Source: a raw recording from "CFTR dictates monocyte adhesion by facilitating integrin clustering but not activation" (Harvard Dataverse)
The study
The authors ask how CFTR, the channel mutated in cystic fibrosis, affects monocyte adhesion and integrins. Flow-chamber recordings were made on three experiment days, with or without the chemokine CCL2 and with 0, 10 or 50 µM CFTR inhibitor.

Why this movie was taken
It is one of many recordings collected to compare monocyte behaviour under flow across these conditions. Here CCL2 is present and cells were treated with 10 µM CFTR inhibitor (compound and timing not recorded); no addition during the movie is recorded. The paper describes a P-selectin and ICAM-1 coating. Monocyte source is not recorded for this assay. Greyscale is transmitted light with DIC-like relief; integrins are not labelled. Dark bands at top or bottom appear to be channel walls. Flow is right to left (inferred). 512 × 512 px, about 0.97 µm per pixel (inferred); 200 frames, 0.3 s apart, 0 to 59.7 s (every third raw frame, no registration or shading correction). Shear stress and time since perfusion began are unknown. 'Rolling' names the assay, not each cell's behaviour.

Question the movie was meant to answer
How do monocytes move along, arrive at, stay on or leave the coated surface under flow in this condition?

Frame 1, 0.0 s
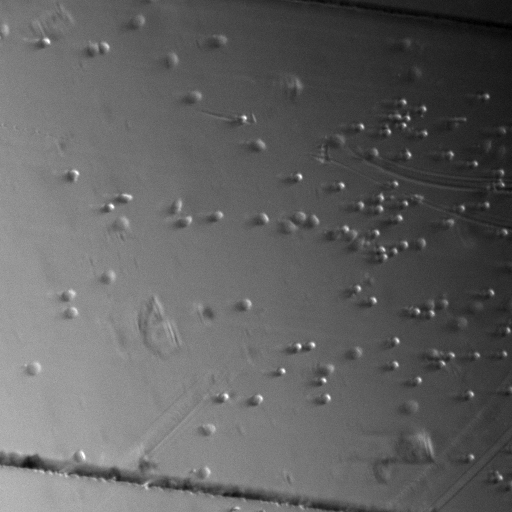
Monocytes leave the blood through a sequence of bonds, which this flow chamber reduces to two immobilised ligands. P-selectin on the coating binds PSGL-1 on the monocyte's microvilli; these bonds form and break within fractions of a second to seconds, so in other work they slow cells into rolling. CCL2, acting through its receptor CCR2, normally triggers inside-out signalling (talin and kindlin recruitment) that extends β2 integrins such as LFA-1, which then hold ICAM-1 firmly against drag. The experiment asks whether partly blocking CFTR, an anion channel, alters that switch from rolling to arrest. The integrins are unlabelled, so their state can only be inferred from how cells move.

Dozens of monocytes already lie within the channel, denser toward the presumed upstream side, several in loose groups or touching pairs. Cells caught earlier may have disturbed local flow and helped capture neighbours, but uneven coating or settling could give the same pattern. Most are round and compact, with no obvious spreading or crawling shape. The crisp cells probably share a plane close to the coating, while the blurred, larger-looking ones probably lie at another depth. One frame cannot separate rolling, arrested and drifting cells; displacement over the next seconds will.

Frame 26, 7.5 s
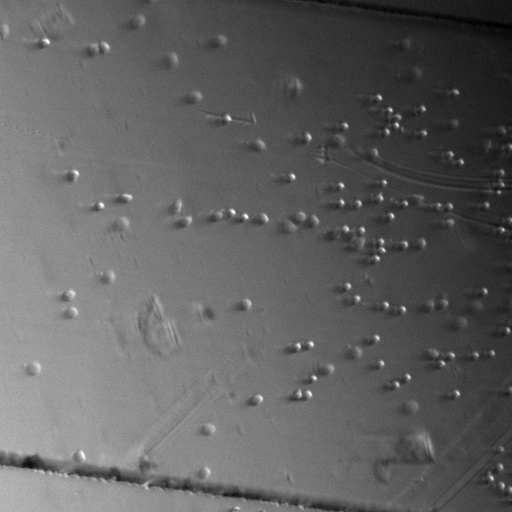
The monocytes are splitting by behaviour: more than half of the crisp cells creep downstream parallel to the channel walls, which supports the inferred flow direction, while nearly as many hold still. Many advance roughly 7 to 30 µm in 7.5 s, about 1 to 4 µm/s, a slow pace compatible with P-selectin–PSGL-1 bonds repeatedly forming at the front and breaking at the rear. Speeds vary: one cell travels about 95 µm, passing two stationary blurred cells, so it is probably held by fewer or shorter-lived bonds. Against some 34 tracked rollers, about 27 crisp cells move less than 0.3 µm/s.

New cells join a downstream row and the group near the lower wall on the upstream side, while a downstream cell in the lower part of the channel leaves its place, so capture and release continue together.

The blurred, larger cells stay put, so the earlier note's drifting option does not fit most of them. They may be integrin-arrested and spread, or stuck on another surface. Holding and rolling cells therefore lie side by side on one coating, as expected if CCL2-triggered arrest is partial, but local ligand could also explain it, and without controls the mix cannot be credited to CFTR inhibition.

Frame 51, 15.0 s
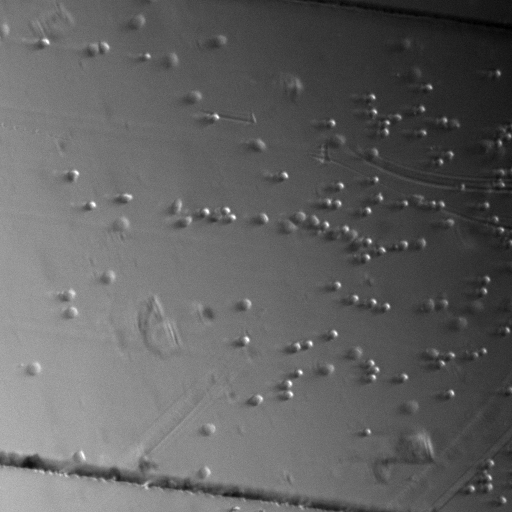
Monocyte capture is continuing, both on open coating and beside cells already held. Between 12.9 and 13.2 s one cell appears on empty surface near mid-channel and then rolls at about 6 µm/s, slowing to about 4 µm/s, as expected if P-selectin bonds brake it straight from the stream. Others land beside neighbours: one between two rollers by 9.3 s, and one just downstream of the mid-channel row by 15.0 s. That placement suggests capture assisted by held cells, through brief PSGL-1–L-selectin contacts or disturbed flow, but chance is possible.

Rolling remains uneven. One cell travels about 40 µm steadily past a fixed blurred cell, while two in the row roughly halve their pace, from about 1–2 µm/s, as they near another. In a three-cell line the front cell, which had rolled at about 3 µm/s, comes to rest by about 10 s and does not move again by 15 s. Strengthening bonds, local ligand or shielding from flow could explain these; integrin arrest is possible but unproven. A crisp touching pair stays fixed throughout, and the blurred cells have now held for 15 s. Another crisp cell leaves its place at 9.9 s as one appears about 20 µm downstream, past a held neighbour, probably a skip rather than loss.

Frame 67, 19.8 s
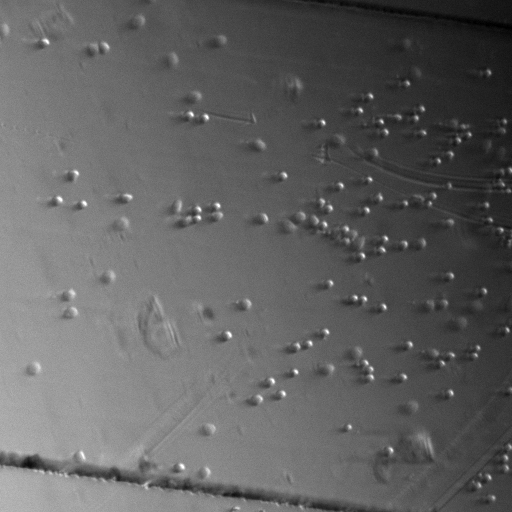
Rolling and capture still outpace arrest. Two monocytes that touched side by side separate: one rolls about 17 µm, near 3.6 µm/s, while its partner covers only about 7 µm. Such close neighbours should feel similar drag, so their difference probably reflects bond number, PSGL-1 display or local P-selectin more than flow speed.

Capture near held cells gains support. At 16.5 s, new monocytes appear just downstream of a slow cell in the upper part of the channel and beyond another nearer the downstream end; at 19.2 s one lands just downstream of a blurred cell at the lower wall. In other work, monocytes tether to adherent leukocytes through L-selectin and PSGL-1 [PMC6527602], although patchy ligand remains possible. One small crisp cell vanishes after 15.3 s, probably released.

In the downstream row most members advance at about 2 µm/s, but one swings beneath its neighbours between 16.5 and 18.9 s, covering about 25 µm (near 10 µm/s) before packing against the leading cells, so slowing there need not mean integrin arrest. A few rollers do stop: one on the upstream side comes to rest by about 17.4 s, and in a separate three-cell line the front cell stays put while the middle one catches up. The fixed pair and blurred cells still hold, without visible crawling.

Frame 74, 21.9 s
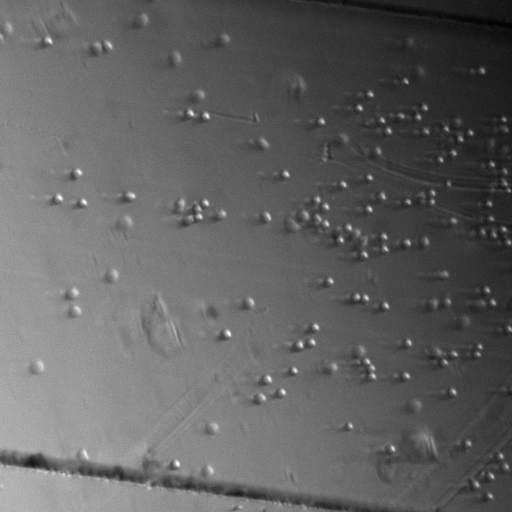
Monocytes keep rolling in bursts rather than settling into arrest. One cell in the mid-channel cluster rolls about 14 µm, near 6–7 µm/s, while a neighbour holds; a roller just upstream of the long-fixed touching pair covers a similar distance and draws nearly level with the pair's rear cell, while the pair stays put. Such unevenness fits a few P-selectin–PSGL-1 bonds turning over by chance, though patchy ligand could contribute. Speeds here are relative to the blurred cells and coating marks, since the whole view shifts about 3–4 µm upstream; several cells that look still therefore advanced at about 1–2 µm/s.

Arrivals and losses continue too. A monocyte appears beside a held cell on the upstream side by 21.0 s and stays. Nearby, a cell that had slowed to about 2 µm/s picks up speed from 21.0 s and at 21.9 s slips downstream and smears along the flow, probably because its last bonds are failing; whether it re-tethers is not yet visible. The blurred cells remain fixed.

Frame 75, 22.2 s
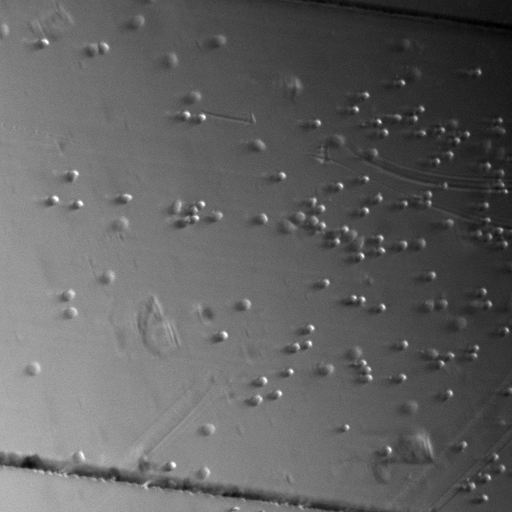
The slow roller that slipped on the upstream side at 21.9 s has not been lost to the stream. It lies farther downstream at about the same distance across the channel, with a compact outline again. Relative to its neighbours it advanced about 8 µm in 0.3 s, or roughly 25–30 µm/s, several times faster than the rollers. That fits a cell that skipped forward and was then braked by new P-selectin–PSGL-1 bonds, so the failing bonds suggested earlier probably did not mean full detachment. One frame cannot show whether it now holds, and a slower moment during exposure would also sharpen its outline.

The other monocytes show little resolvable rolling over this interval. Nearly all of them, including the blurred cells, move about 4 µm together with the coating marks and channel wall, so the view has moved rather than the cells. The blurred cells and side-by-side pairs therefore keep their attachments, with no clear spreading.

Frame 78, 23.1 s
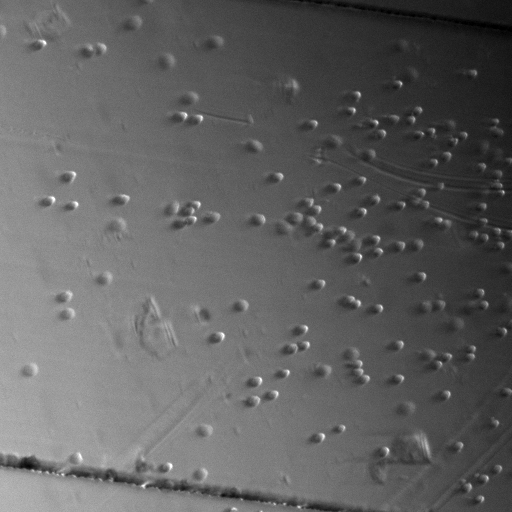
Capture from the stream is continuing, and the bonds can brake a monocyte quickly. Near the lower wall, a monocyte appears by 22.8 s on surface that was empty at 22.5 s, about 20 µm downstream of a small crisp cell, and barely advances in the next 0.3 s. New P-selectin–PSGL-1 bonds probably stopped it within that gap, too soon to infer integrin arrest. By 22.8 s another lies just downstream of a blurred cell on the upstream side. Both positions suit capture helped by a held neighbour, though neither contact was seen. Close to the upstream lower edge, one cell of a group is no longer visible, probably released.

The monocyte that skipped forward by 22.2 s has regained its grip: relative to the coating marks it covers about 7 µm in 0.9 s, slowing from about 10 to 5 µm/s, as expected if it adds P-selectin–PSGL-1 bonds step by step rather than arresting at once. Many others move no more than 1–3 µm/s. Blurred cells hold. Crisp cells look broader and oval together across the channel, so a focus change is likelier than spreading.

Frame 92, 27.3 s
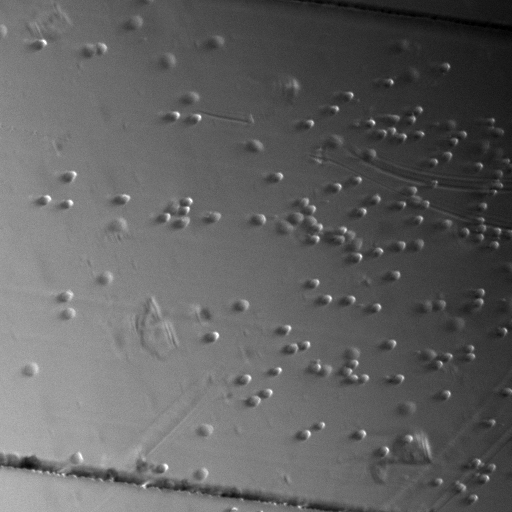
Rolling monocytes are now working their way around held neighbours, and crowding shapes their path without stopping them. In one mid-channel pair the rear cell draws alongside its partner, then by 24.6 s lies about 18 µm ahead of it. It covers about 15 µm of that in the 0.3 s to 24.0 s, near 50 µm/s, then slows to about 2–3 µm/s while the partner stays put. This probably reflects a few P-selectin–PSGL-1 bonds failing and new ones braking the cell.

Capture beside held cells gains support. One monocyte appears at the edge of a small group by 25.2 s, advances to a blurred cell and reaches its downstream side by 27.3 s, when another newcomer occupies the same first landing spot. Reuse of that spot fits neighbour-assisted tethering, but also a ligand-rich patch.

Elsewhere a solitary cell rolls about 6 µm/s, and another passes a fixed touching pair at about 4 µm/s. The blurred cells and many crisp ones hold, without visible spreading; held monocytes now outnumber rollers among those that can be followed, so arrest may be common though not universal.

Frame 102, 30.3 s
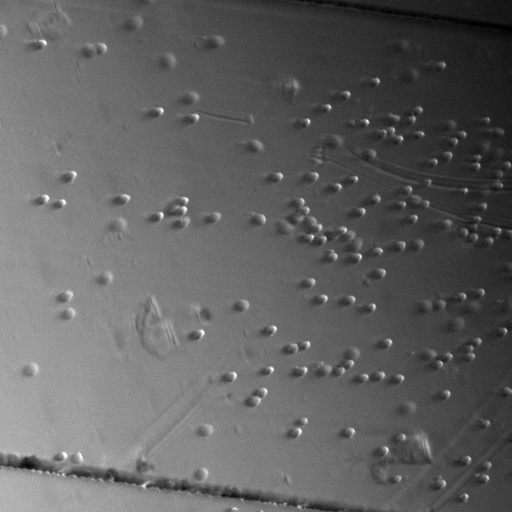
Some monocytes are now hopping between sites instead of simply rolling or leaving. In a lower mid-channel group, one cell disappears from its place by 27.9 s, while another appears beside a blurred neighbour about 35 µm downstream. At the same moment a smear extends downstream from the group, and by 28.2 s a cell sits beside a small roller. These probably represent release and re-tethering, but individual identities are uncertain. The last hold is brief: that visitor is gone by 29.4 s, as expected if only a few P-selectin–PSGL-1 bonds formed.

Other captures last longer. A newcomer between two held cells in this row remains from 28.8 s to 30.3 s, while one landing just downstream of a held cell by 29.7 s continues at about 20 µm/s. This adds support for neighbour-assisted capture, though ligand patches remain possible.

Several solitary cells roll steadily near 5 µm/s, yet a nearby touching pair and the blurred cells stay fixed. Neighbouring monocytes therefore still differ in grip; lasting attachment alone does not identify integrin arrest.

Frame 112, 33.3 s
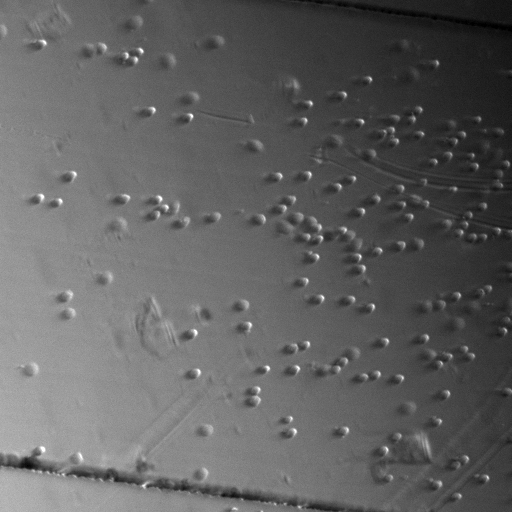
Monocytes are now being captured as a clump as well as singly. At least two appear together by 30.9 s on bare surface downstream of a fixed blurred cell, with three distinguishable by 33.3 s, so they probably arrived already attached to one another. The clump slows from roughly 30 µm/s to about 4 µm/s or less within about a second, as expected if P-selectin–PSGL-1 bonds accumulate across several cells. Its place of arrival also suits neighbour-assisted capture.

Elsewhere, rollers lose and regain their hold. A solitary lower cell surges about 15 µm between 31.8 and 32.4 s, then drops to about 4 µm/s. Over the same gap, an upper cell in a mid-channel stack jumps about 25 µm to beside a held neighbour and stays, and a third resumes rolling after a pause. Independent bond failures could explain this; a brief flow pulse might contribute, but many neighbours barely move. The blurred cells and several touching pairs hold.

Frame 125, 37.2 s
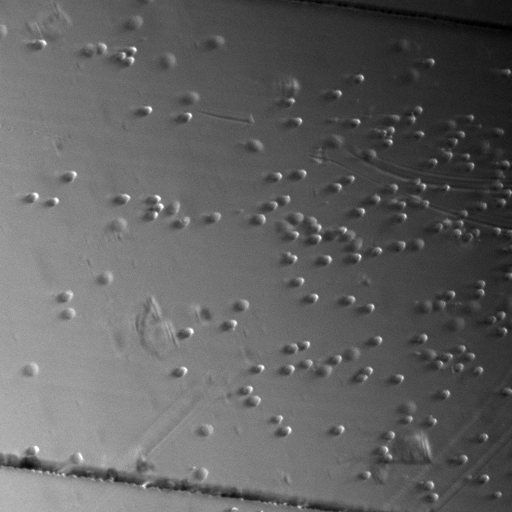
Held neighbours are steering the rollers as well as slowing them. Beside the mid-channel cluster, one monocyte starts alongside a held cell, swings around it and finishes about 30 µm downstream, almost in line with it. It shifts roughly 8 µm sideways, against the straight paths of most rollers, so the fluid curving around its partner, or a brief cell–cell contact, probably guides it. Its pace rises after it clears the partner, from about 6 to as much as 15 µm/s, suggesting that contact or shielding had slowed it; fewer P-selectin–PSGL-1 bonds could do the same.

On the upstream side, two monocytes arrive close together by 34.5 s and are about 20 µm apart by 37.2 s, the leader now beside a held group. A nearby visitor seen at 35.4 s is gone by 36.0 s.

A three-cell clump near the upper wall creeps together at only 1–1.5 µm/s, consistent with shared bonds, but it has not arrested. The blurred cells stay fixed.

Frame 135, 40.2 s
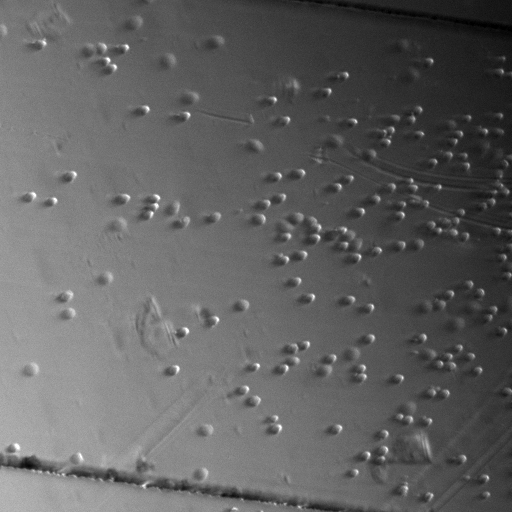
The loosely coupled clump near the upper wall is breaking up. Its three monocytes stay together until about 39.0 s, then separate: one advances only about 7 µm over the interval, while the other two cover roughly 15 µm and move sideways around a held neighbour. Fluid curving past that neighbour or cell–cell contact probably guides them. Whatever joined the clump was evidently weaker than drag plus uneven gripping, so the shared bonds suggested earlier were temporary, and its slow creep did not lead to arrest.

By 40.2 s, new monocytes sit just downstream of several held cells, including two near the lower upstream side. This adds support for neighbour-assisted capture, though patchy ligand still fits. In a mid-channel pair, the rear cell closes on the front at about 8 µm/s while the front averages under 3 µm/s, again suggesting different numbers of P-selectin–PSGL-1 bonds. A lower roller reaches a fixed blurred cell. The blurred cells still hold, without visible spreading.

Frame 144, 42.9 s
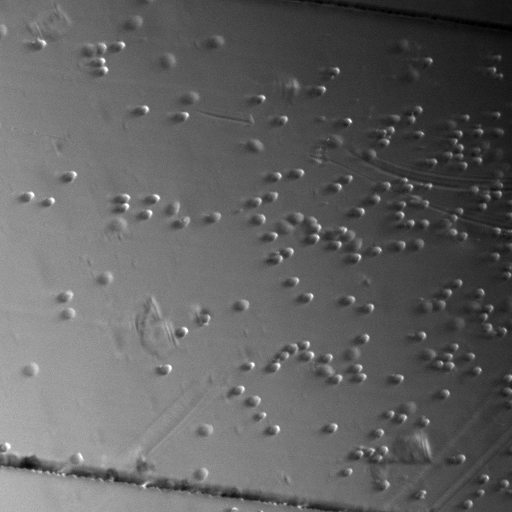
Release and recapture now look linked: a monocyte that loses its hold can lodge against the next held cell. In the downstream mid-channel stack, the middle of three cells leaves between 42.0 and 42.3 s and by 42.3 s one is already touching a stationary neighbour about 20 µm downstream, settling beside it by 42.6 s. If it is the same cell, it averaged about 65 µm/s, far above rolling speed, so nearly all its P-selectin–PSGL-1 bonds probably failed before new bonds or cell–cell contact braked it.

Neighbour-assisted capture gains further support. In the lower mid-channel group, a monocyte lands just downstream of a slow roller by 41.7 s, then travels about 10 µm by 42.9 s. Another appears as a smear just downstream of a touching pair at 42.6 s and reaches a blurred cell by 42.9 s; both members of the pair keep their places, so it probably came from the stream.

Other monocytes roll at roughly 4–7 µm/s, and one lower cell leaves its nearly stationary partner. The blurred cells and many crisp ones hold without spreading, while several rollers elsewhere have slowed to a stop, so rolling and firm holding continue side by side.

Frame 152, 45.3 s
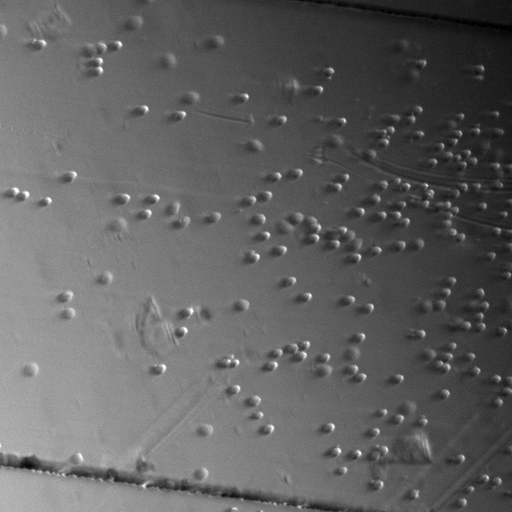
Monocytes that lose their hold are briefly returning to near-stream speed, then being caught beside the next cell along the same flow line. In the lower mid-channel group, one works around a blurred cell, reaches its downstream side by 45.0 s and is gone at 45.3 s, when a slow roller about 65 µm downstream gains a partner. In the downstream stack, the lower cell leaves between 44.4 and 44.7 s; at 44.7 s a smear lies beside a slow cell roughly 80–100 µm away, and by 45.0 s a compact monocyte sits just downstream of that cell. Both paths run parallel to the walls. If identities match, speeds were at least 200–250 µm/s, so P-selectin–PSGL-1 tethering was probably lost completely. The slow roller, previously near 2 µm/s, also jumps at least 8 µm, perhaps pushed by the arrival.

A crisp cell overlapping a fixed blurred one creeps at about 3 µm/s, then reaches roughly 20 µm/s as it clears it, suggesting contact or shielding had slowed it. Other blurred cells hold, still without visible spreading.

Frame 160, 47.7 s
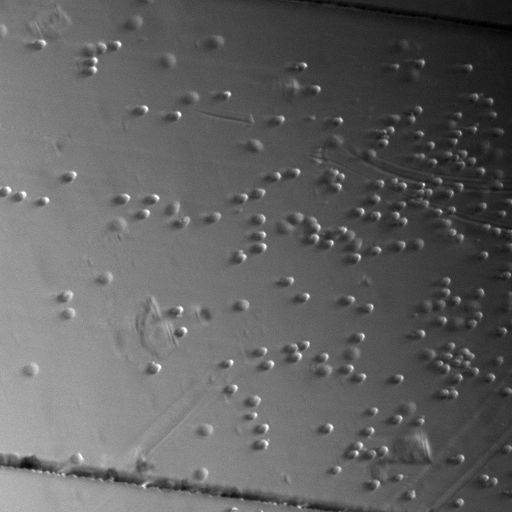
Monocytes are again arriving in clumps, and these are slowed in places where others already hold. By 47.7 s several cells pack tightly into a held group on the lower upstream side, and a smaller cluster joins a pair in the upper mid-channel; both landings take 0.3 s or less. Arriving together suggests cells already stuck to one another, braked by shared P-selectin–PSGL-1 bonds or contact with held cells; how long they stay is not yet visible.

Single grips remain fragile. The visitor that reached the lower slow roller at 45.3 s is gone by 45.6 s, so that contact was fleeting. Near the upper wall a monocyte jumps about 25 µm in 0.3 s, then slows to about 3 µm/s, as expected if most bonds failed before new ones formed. Another lands beside a lower roller by 47.4 s.

Solitary rollers continue at about 4–8 µm/s, one drawing level with two slower neighbours. The blurred cells and many crisp ones hold, without visible spreading, so firm holding is widespread but still shared with rolling.

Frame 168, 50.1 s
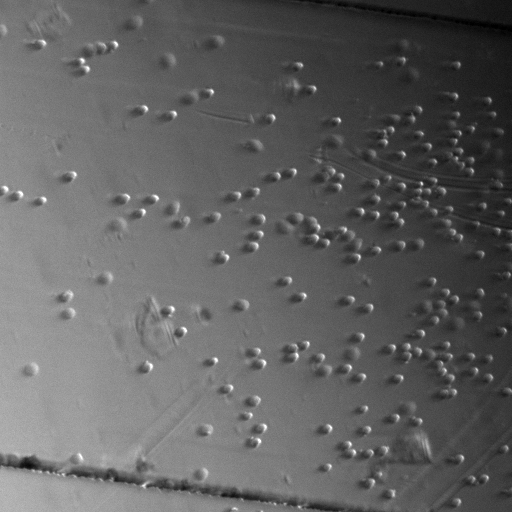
The large clump that reached the lower upstream group at 47.7 s is braked there only briefly. Its monocytes stream downstream around a fixed blurred cell in about a second, then fan out into loosely spaced singles and pairs. The front cell travels at roughly 25–30 µm/s until 49.2 s, then drops to about 6–7 µm/s. Drag probably pulled weak cell–cell contacts apart while each monocyte formed its own P-selectin–PSGL-1 bonds. A clump can therefore seed several separate rollers, though uneven bond numbers rather than weak cohesion could have split it. The blurred cell does not shift as they pass, showing a much firmer hold.

The smaller mid-channel cluster remains beside its held pair, with little net advance. Elsewhere, several solitary cells still roll at about 6–8 µm/s, and one near the upper wall comes up against a blurred cell. None of these cells shows obvious spreading, so the clump's braking looks like renewed rolling, not integrin arrest.

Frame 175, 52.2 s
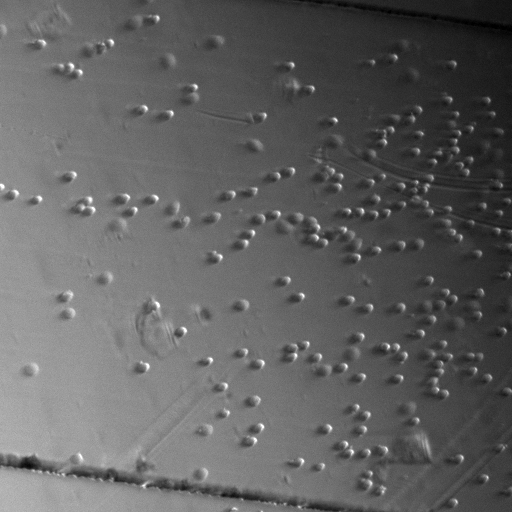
Capture still outpaces release, so the number of monocytes on the coating keeps rising, yet holding on beside a neighbour is often a stopover. One monocyte appears beside a blurred cell on the upstream side by 50.4 s, lingers, then leaves at roughly 15–20 µm/s before slowing to about 8 µm/s on bare coating. Its P-selectin–PSGL-1 bonds, or shielding by the neighbour, probably braked it without lasting arrest.

Another fills a gap in the mid-channel group by 51.6 s and stays, while a small clump reaches the downstream row between 51.0 and 51.6 s and keeps moving together. Near the upper wall, a newcomer lands upstream of a blurred cell and creeps at about 3 µm/s, so tethering just downstream of a held cell cannot explain every capture; direct collision or local ligand also fits.

One roller passes around a fixed blurred cell at about 7 µm/s, and a lower pair separates as one cell outruns its nearly still partner. The blurred cells hold without visible spreading.

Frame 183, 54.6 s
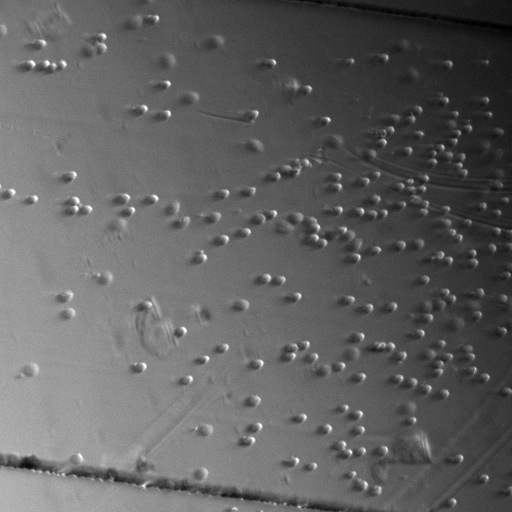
Landing beside a held cell leads to rolling rather than arrest here. Between 53.1 and 53.4 s a monocyte appears touching the downstream side of a lone mid-channel cell, then pulls ahead at about 6 µm/s while its neighbour creeps near 2 µm/s. Its landing site strengthens the case for neighbour-assisted capture, and its slow exit suggests P-selectin–PSGL-1 bonds took over the braking.

Clustered cells are also changing places. Around 53.4–53.7 s newcomers reach a mid-channel group as its downstream members leave; by 54.3 s a small clump packs against a held pair roughly 30 µm farther downstream. These are probably the departing cells, perhaps dislodged by collision, though a separate arrival is possible. Two members of the original group keep their places.

Near the upper wall, a monocyte leaves a fixed blurred cell, averaging about 11 µm/s. On the lower upstream side, a stacked group loosens into a spaced line. Blurred cells hold without visible spreading.

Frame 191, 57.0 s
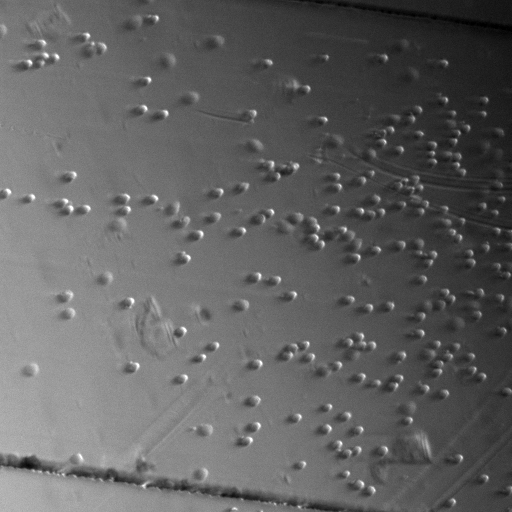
Monocytes are still passing between three states: free flow, rolling and temporary holding beside neighbours. In the lower mid-channel region, a small clump smears along the flow, covers roughly 15–20 µm by 55.5 s and packs around a held cell. It then slows from near 20 µm/s to about 4 µm/s or less, probably because contact or shielding lowers drag while P-selectin–PSGL-1 bonds accumulate. The held cell does not budge.

The opposite happens near the lower wall: a slow monocyte surges at 56.1 s, loses its sharp outline and is gone by 56.7 s, so slow motion had not become durable arrest. A faint streak about 60 µm long near the upper wall at 57.0 s is probably an untethered cell, showing how strongly bonds brake the rollers.

Several solitary cells roll at about 7–10 µm/s, while a touching pair separates as its front cell advances about twice as far. The blurred cells hold without visible spreading.

